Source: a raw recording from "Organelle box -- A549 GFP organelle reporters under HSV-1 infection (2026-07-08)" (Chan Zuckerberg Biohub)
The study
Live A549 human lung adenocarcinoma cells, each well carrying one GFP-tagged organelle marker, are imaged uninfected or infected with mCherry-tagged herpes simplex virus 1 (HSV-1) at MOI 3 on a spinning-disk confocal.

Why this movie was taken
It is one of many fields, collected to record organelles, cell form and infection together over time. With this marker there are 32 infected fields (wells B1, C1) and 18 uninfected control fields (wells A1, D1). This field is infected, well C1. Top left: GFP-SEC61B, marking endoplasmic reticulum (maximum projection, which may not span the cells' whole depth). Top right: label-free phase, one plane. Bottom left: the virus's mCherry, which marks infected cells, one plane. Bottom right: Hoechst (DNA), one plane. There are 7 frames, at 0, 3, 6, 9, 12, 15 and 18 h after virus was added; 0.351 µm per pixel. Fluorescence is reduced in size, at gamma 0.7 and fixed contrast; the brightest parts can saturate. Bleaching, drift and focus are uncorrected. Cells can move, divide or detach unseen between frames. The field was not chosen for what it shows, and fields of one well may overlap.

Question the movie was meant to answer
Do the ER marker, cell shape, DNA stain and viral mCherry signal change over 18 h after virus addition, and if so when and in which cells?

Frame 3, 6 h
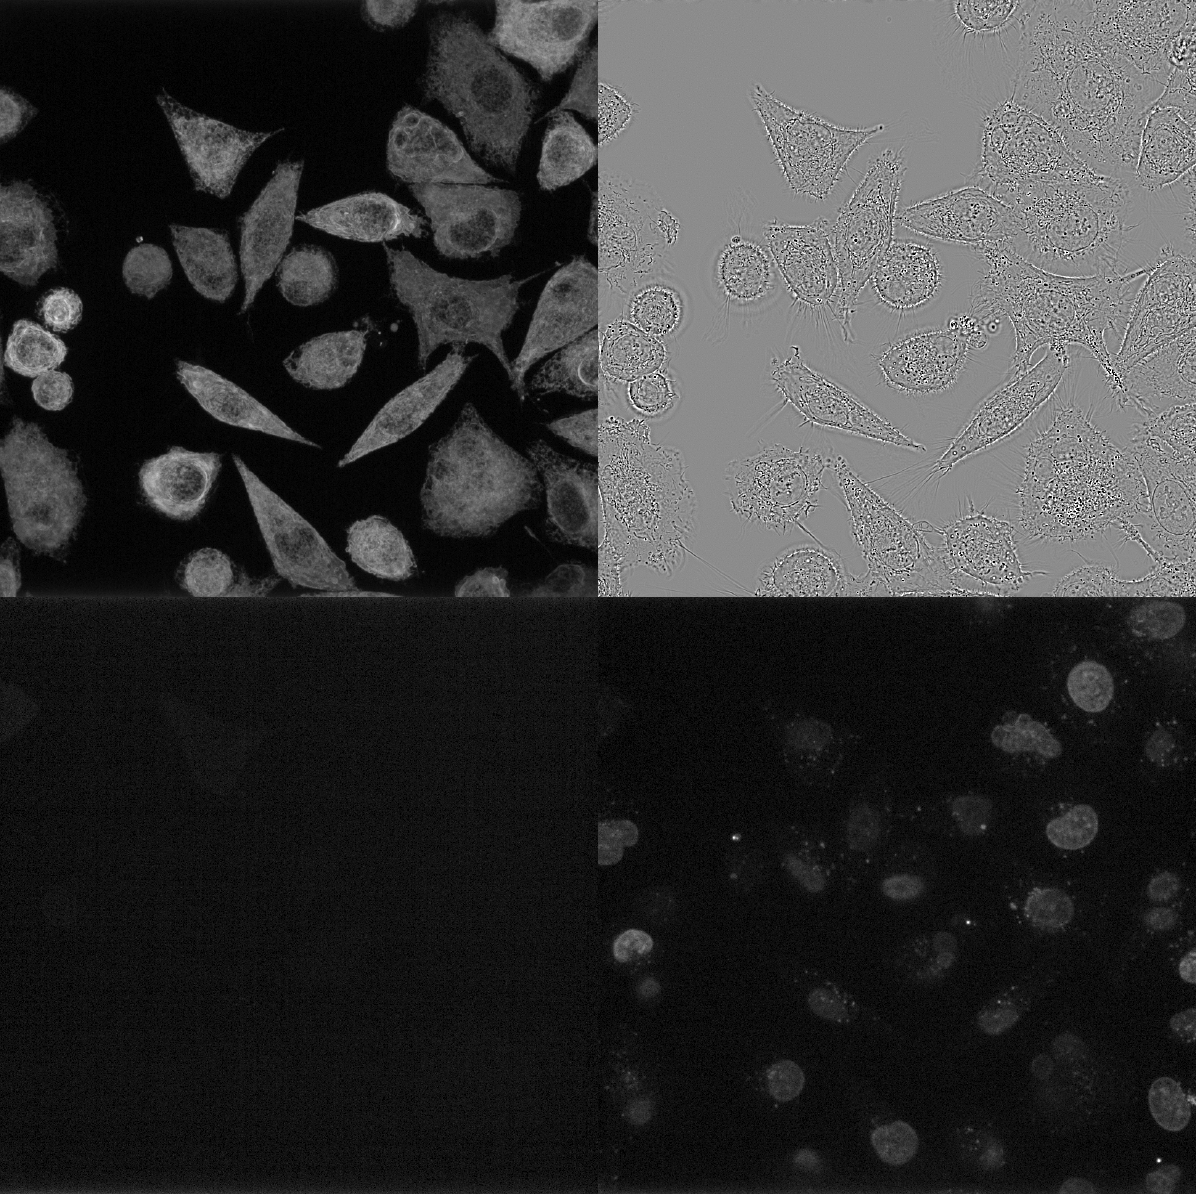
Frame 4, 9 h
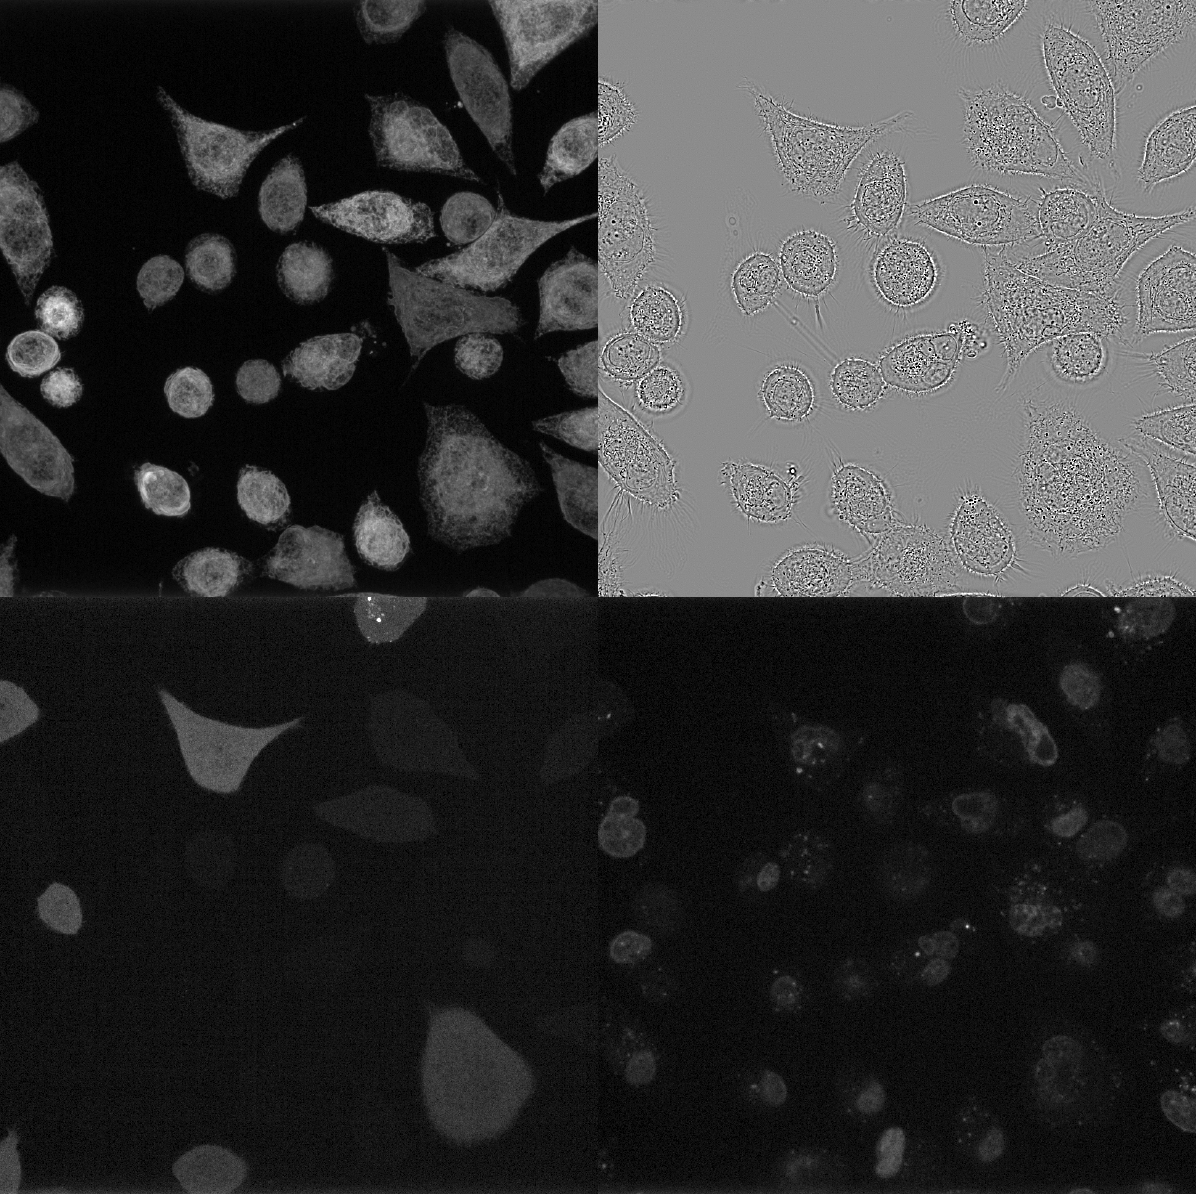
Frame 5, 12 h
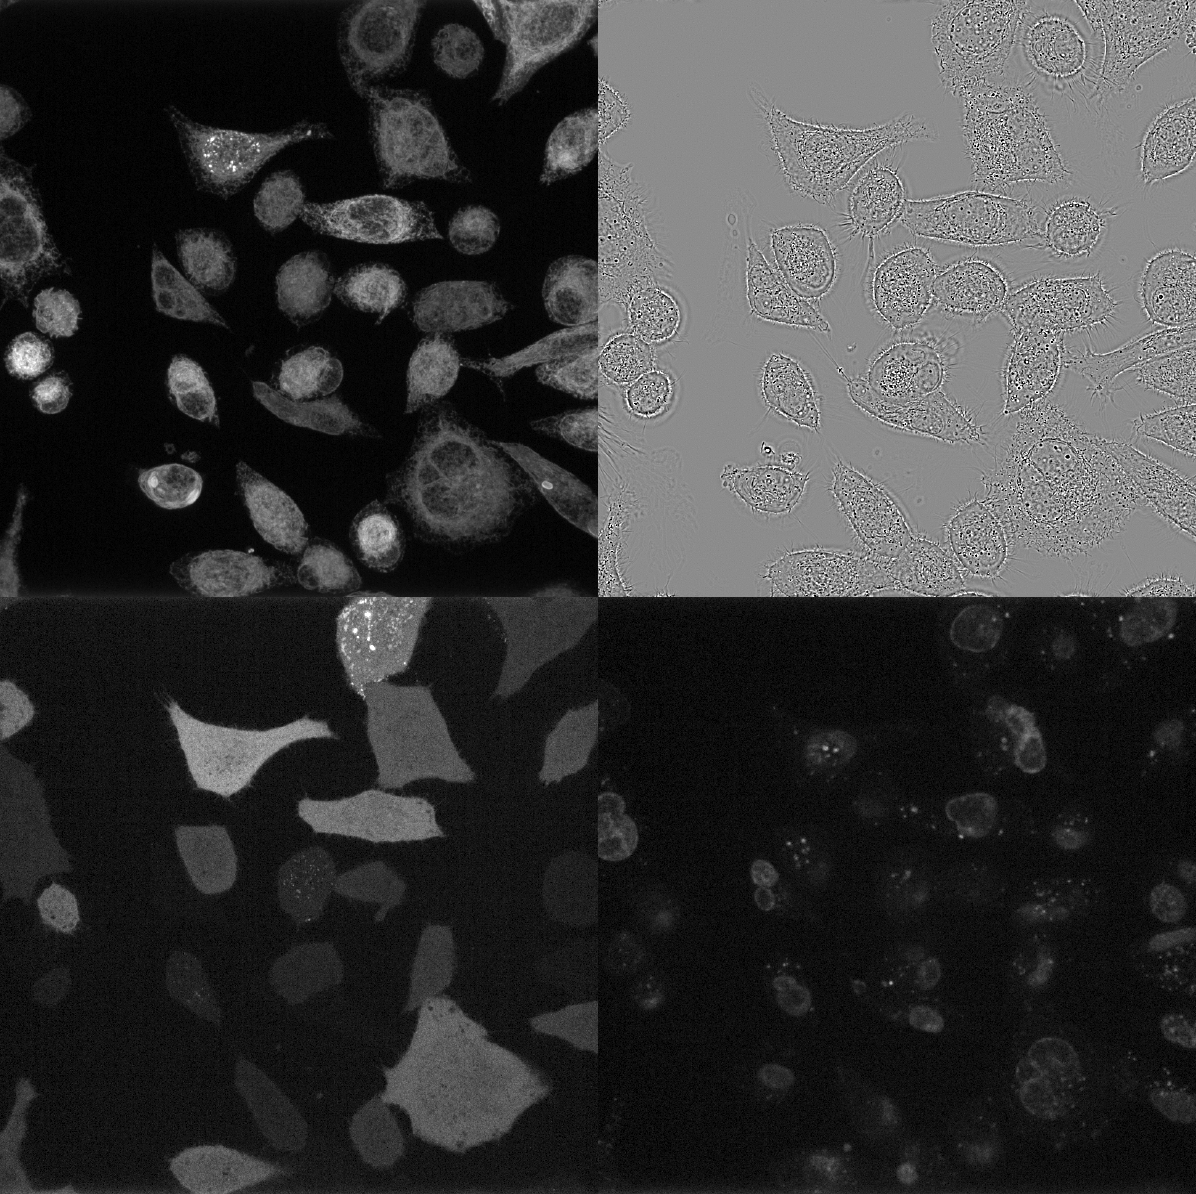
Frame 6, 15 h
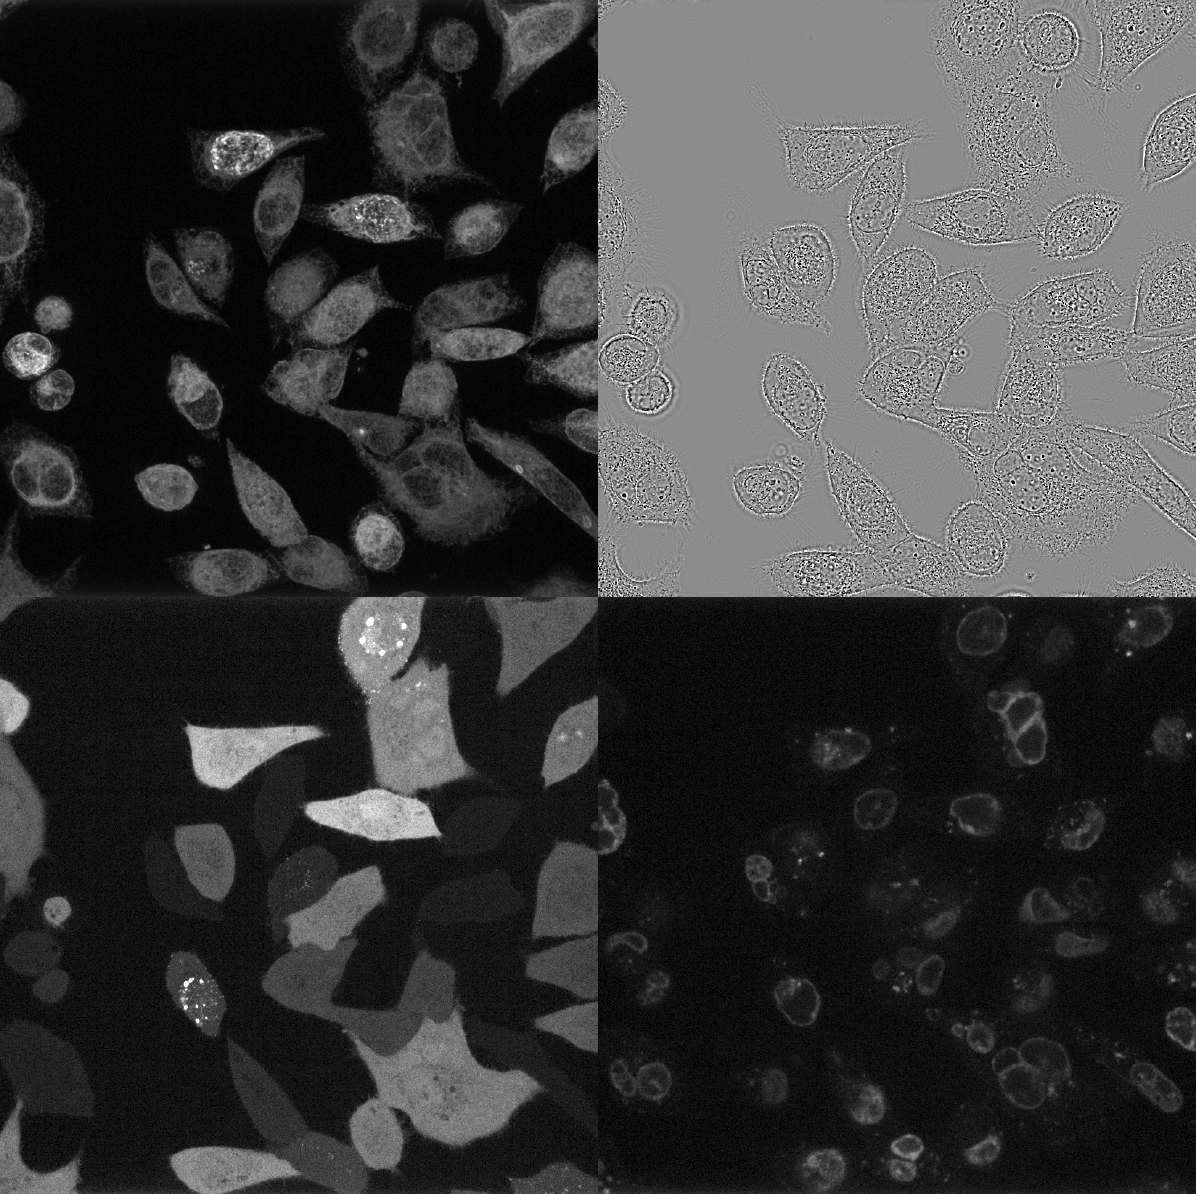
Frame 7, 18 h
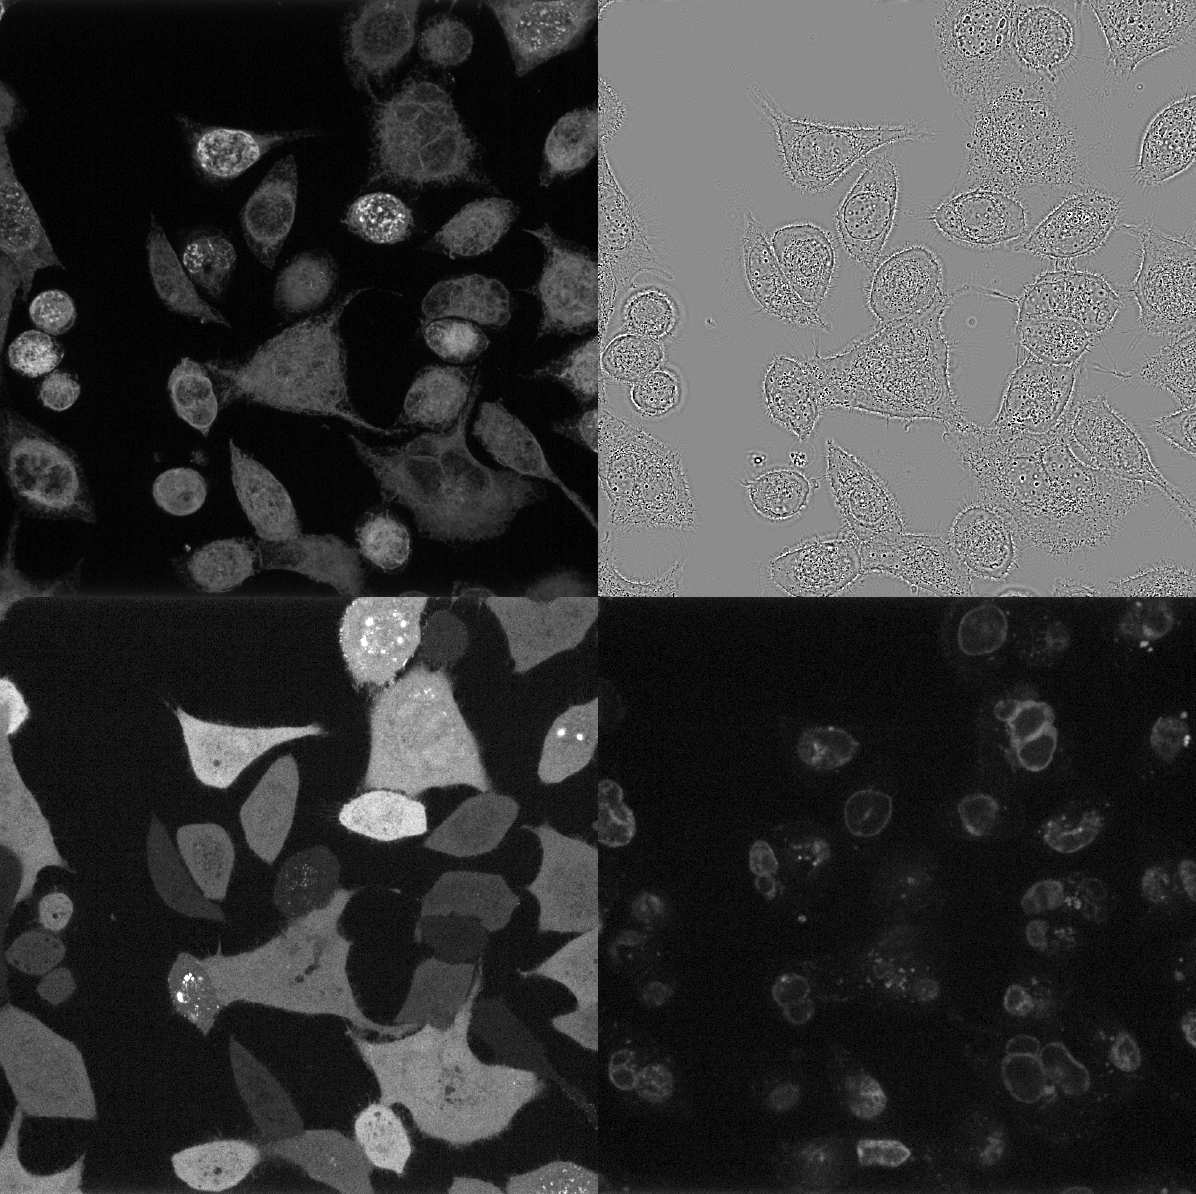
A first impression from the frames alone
Infected cells gather SEC61B into perinuclear puncta on a schedule that mCherry level does not predict. Seen: the triangular cell turns a reticular ER into bright SEC61B puncta over or around its nucleus by 12 h, the spindle cell follows by 15 h, and several other cells by 18 h. The upper-edge and lobed-nucleus cells reach similar mCherry by 18 h with a reticular ER. Known: HSV-1 remodels the nuclear envelope, and viral glycoproteins are made at the ER. Inference: a cell-specific switch, such as time since late gene onset, envelope folding, ER stacking or overexpressed GFP-SEC61B, sets the change rather than reporter amount. The puncta lie over the Hoechst area, but a projection cannot say whether they are inside, above or around the nucleus. The notes report the puncta in other infected fields and not in the three controls examined.

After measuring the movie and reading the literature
Infected cells bead an ER protein around nuclei
In a minority of herpes-infected lung cells, but not in some neighbours with as much viral reporter, a tagged protein of the endoplasmic reticulum gathers 12 to 18 hours after infection into bright beads over the nucleus.

Not run, because the data shown lack them: depth of the beads, an endogenous ER or lamin marker, and a blind count. Cause and membrane position are therefore untested. My automatic bead counts also failed to separate infected from control cells cleanly, so absence in controls rests on inspection.

What is seen: in HSV-1-infected A549 cells the ER marker GFP-SEC61B can leave its net-like form and gather into bright beads over the nucleus. In the main movie 5 cells do so: one by 12 h, two more by 15 h, two by 18 h. At 18 h their bead contrast is 2.13-3.50, against 1.25-1.54 in 6 comparison cells; at earlier times the measure overlaps, with some non-beaded windows high. Beads occur in 20 hand-labelled cells across 4 of 4 infected fields from two wells, and were not seen in 2 of 2 controls.

The reporter mismatch largely holds. The round and lobed cells have mCherry of 1224 and 1128 without beads, while three beaded cells have 347-720. The upper-edge cell named by the first reader is too dim in GFP to be a fair comparison. Over four fields, 16 beaded among 103 rough segments, mCherry at 18 h gives AUC 0.47 (0.41-0.59 at other times), GFP 0.51-0.59. Imperfect outlines and unblinded labels mean a modest dependence could be missed. Beads followed clear mCherry by 3-6 h in 5 of 5 cells; four cells with reporter at 9 h had none at 18 h, with caveats. A schedule or switch is not shown by seven frames, and time since onset was not properly tested.

In 3 hand-picked multinucleate outlines beads lie over one nucleus and not clearly over another; in 2 of the 3 that nucleus has ring-like DNA stain. A local nuclear cause is possible, but late fusion or overlap would look the same.

Could projection produce it? Projection can stack ER above a nucleus and decides nothing about depth, but it should not make discrete beads in a spread cell and leave rounded neighbours smooth. Saturation is negligible, and display gamma is the same in controls. No averaging over time was used; movement between 3 h frames limits onset timing.

ER condensation around the nucleus in HSV-1 infection is known: the nearest paper I opened, PMC9262197, states it and cites Maeda 2017, which was not open. Nuclear-rim puncta of other proteins are known (PMC6107581). What remains as possibly new is live SEC61B beading that varies between cells with similar reporter, and perhaps between nuclei. The record reports no result.

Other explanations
1. Tag-dependent aggregation or stacking of GFP-SEC61B, perhaps triggered by infection (about 20%). For: only a tagged marker; smooth bright rings or bodies in infected and some rounded control cells. Against tag level alone: beads in dim cells (254, 272), GFP AUC 0.51-0.59, brighter control cells reticular. 2. Time since infection alone (about 10%). For: 3-6 h lag in 5 of 5. Against: the 4 non-beaded early cells, one too dim to judge and one with weak early reporter. The four-field onset test failed: only 12 segments had complete links, so this rival is not excluded. 3. Rounding/projection (about 5%): the spindle cell rounds as beads densify, but the triangular cell beads while spread and many rounded cells are smooth. 4. Dying cells (about 5%): the triangular cell keeps mCherry and outline 6 h after beads; no death marker. For beads over one nucleus only: late fusion of cells at different stages, or two overlapping cells, would look the same; in one B1_8 case the second nucleus appears only at 12 h.

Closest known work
Nearest opened: PMC9262197 (passages), soft X-ray tomography of HSV-1 cells, which states that the ER condenses around the nuclear rim, citing Maeda 2017 (PMC5446647; tried, not open). Same: ER gathers at the nucleus late. Left as new at most: live SEC61B beads, and their mismatch with reporter level. Maeda may show similar structures; I could not check. PMC6107581 (opened, passages): CHMP4B puncta at the nuclear rim in HSV-1 infection, not associated with calnexin; UL34/lamin puncta and inner-membrane invaginations when ESCRT-III is depleted. Same: puncta at the nuclear membrane; differs: other proteins, no live ER marker. PMC7948757 (opened, passages): staged reporter virus and organelle change; the passages returned contained no ER result. PMC6080407 (opened, passages): virions in perinuclear space and ER. PMC8146395 (opened, passages): egress review, cites Maeda. Abstracts only: PMC4181793 and PMC12548478 (herpesvirus-induced nucleoplasmic reticulum), PMC8706699 (de-envelopment), PMC6019657 (small-tag Sec61beta overexpression bundles ER).

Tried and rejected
Spot detectors in checks fired on ordinary ER mesh, including controls at 0 h. In a check (5-spot rule) controls scored as many or more positive cells at 18 h (A1_2 25 of 42, D1_6 17 of 42; infected 10-13 of 29-40): this test failed to support the finding. Spot area (ratio >0.9) rose from 9 to 18 h in 4 of 4 infected fields (46.7 to 121.8, 11.7 to 74.4, 13.6 to 74.6, 28.3 to 72.8) and little or not in controls (36.0 to 40.9, 22.6 to 15.7), but infected C1_6 began at 56.9. Cluster detector (threshold 1.8), 15 plus 18 h: 25 clusters in 4 infected fields, 8 in A1_2, 0 in D1_6. At threshold 1.6 A1_2 had as many clusters as any infected field or more (8 and 7). Control clusters at 15-18 h have low local Hoechst (4-27) and infected ones 56-249, but that split was found after seeing the results, and one control cluster at 12 h (63) and one 0 h infected-field cluster (82) break it. Nuclear/cytoplasmic ratio fell from 1.40 to 0.86 in the triangular cell, against gathering at the nucleus if taken at face value; the Hoechst mask had shrunk from 931 to 327 px, so I reject it. Integrated spindle GFP fell 3.47e6 to 1.82e6 from 12 to 18 h; its mask merged neighbours at 6 h.

